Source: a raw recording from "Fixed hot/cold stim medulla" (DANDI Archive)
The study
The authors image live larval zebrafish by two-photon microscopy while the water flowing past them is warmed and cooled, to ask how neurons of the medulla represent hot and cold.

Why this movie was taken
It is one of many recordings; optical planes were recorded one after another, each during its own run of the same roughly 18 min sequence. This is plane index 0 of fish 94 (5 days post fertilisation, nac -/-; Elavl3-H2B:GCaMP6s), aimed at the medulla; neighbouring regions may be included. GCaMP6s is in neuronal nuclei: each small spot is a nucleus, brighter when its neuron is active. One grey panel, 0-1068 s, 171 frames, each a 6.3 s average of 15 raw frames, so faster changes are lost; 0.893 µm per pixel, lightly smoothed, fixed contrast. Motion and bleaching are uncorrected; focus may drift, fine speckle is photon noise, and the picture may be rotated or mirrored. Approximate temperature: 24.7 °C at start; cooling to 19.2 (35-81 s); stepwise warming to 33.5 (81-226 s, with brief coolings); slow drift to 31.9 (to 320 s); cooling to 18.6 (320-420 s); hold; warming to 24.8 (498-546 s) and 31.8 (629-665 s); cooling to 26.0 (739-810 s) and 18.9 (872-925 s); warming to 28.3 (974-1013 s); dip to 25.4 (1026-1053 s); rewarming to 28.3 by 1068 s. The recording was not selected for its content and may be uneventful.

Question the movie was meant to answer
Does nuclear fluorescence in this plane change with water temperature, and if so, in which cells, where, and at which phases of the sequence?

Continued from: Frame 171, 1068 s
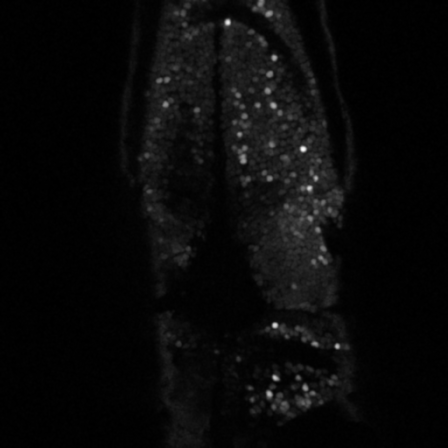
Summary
In other larval zebrafish work, skin temperature reaches the hindbrain through somatosensory neurons. Here, sparse neurons appear to carry different parts of that signal, while broad bursts recruit many others. The midline columns are the clearest thermal group. They were on during all four large coolings (38-82 s, 377-420 s, from about 785 s, 873-925 s), some lasted through cold holds (465 s, 974 s), and most were dark within tens of seconds of warming (107 s, 540 s, 993 s). A subset also fired at 24.8-25.1 °C (584-628 s), though silent at 24.7 °C initially, so they do not simply read temperature. The main body of the lateral patch was brightest in each cold period and dim in warmth. The opposite medial cluster responded most in the long cooling out of heat, then faded in the hold. The chain beside the curved gap does not follow temperature consistently. Bursts at 126, 810 and 842 s probably reflect movement or arousal. Most column cells that were already active did not join the last burst, which left a different active set at 867 s. By 1068 s most activity had subsided.

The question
Yes, in selected cells. Midline columns in both lobes respond to cooling and some persist in cold (44-82, 383-496, 880-974 s). The main lateral patch rises with deepening cold (63-82, 402-465, 917-974 s), while its outer cells also fire irregularly in warmth. The opposite medial cluster favours cooling from heat (346-427 s). A recording one plane away in this fish, in a separate run, shows similar cold-active columns and patch and the same kind of medial cluster, but no comparable burst near 842 s. No group follows heat reliably. A lateral row flares near 24 °C in slightly cooling (126 s) and in warming (540 s) water. One fish, unrecorded swimming and a fixed sequence prevent firm tuning. The tissue also slides by up to about 8 µm partly in step with temperature, so focus changes could mimic some responses. The lobes are probably dorsal medulla, with the fourth ventricle and cerebellum beyond, but this is not confirmed by a marker.

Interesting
1. Midline columns depend on thermal history. They began near 24 °C in the first two coolings, but near 28 °C after the later warm hold, and partly fired at 25 °C after cold. Yet a brief cooling from 30 to 28.5 °C (178-197 s) and the dip from 28.4 to 25.4 °C (1026-1053 s) recruited almost none. They may need a long or large fall relative to a slowly adapting reference. Moderately confident; test by reaching one temperature from warm and cold in random order, varying the depth and duration of cooling.

2. The burst from 842 s, in slowly drifting water, left separated mid-lobe neurons firing at 867 s, and many lasted through the next cold, past 974 s. Meanwhile, most column cells already active dimmed. This could be a lasting post-swim or arousal state that competes with the cold response. Moderately confident that firing persisted, less of its cause; test with tail or motor-nerve recording, with and without temperature steps.

3. The chain was bright at 24.7 °C, through the first cold (75 s) and on the hot plateau, mostly silent in the second cold, and bright again in the last one after the burst. State or thermal history fits better than inhibition by cold. Low to moderate confidence, since focus moved; test with long randomised holds, behaviour recording and a calcium-independent nuclear marker.

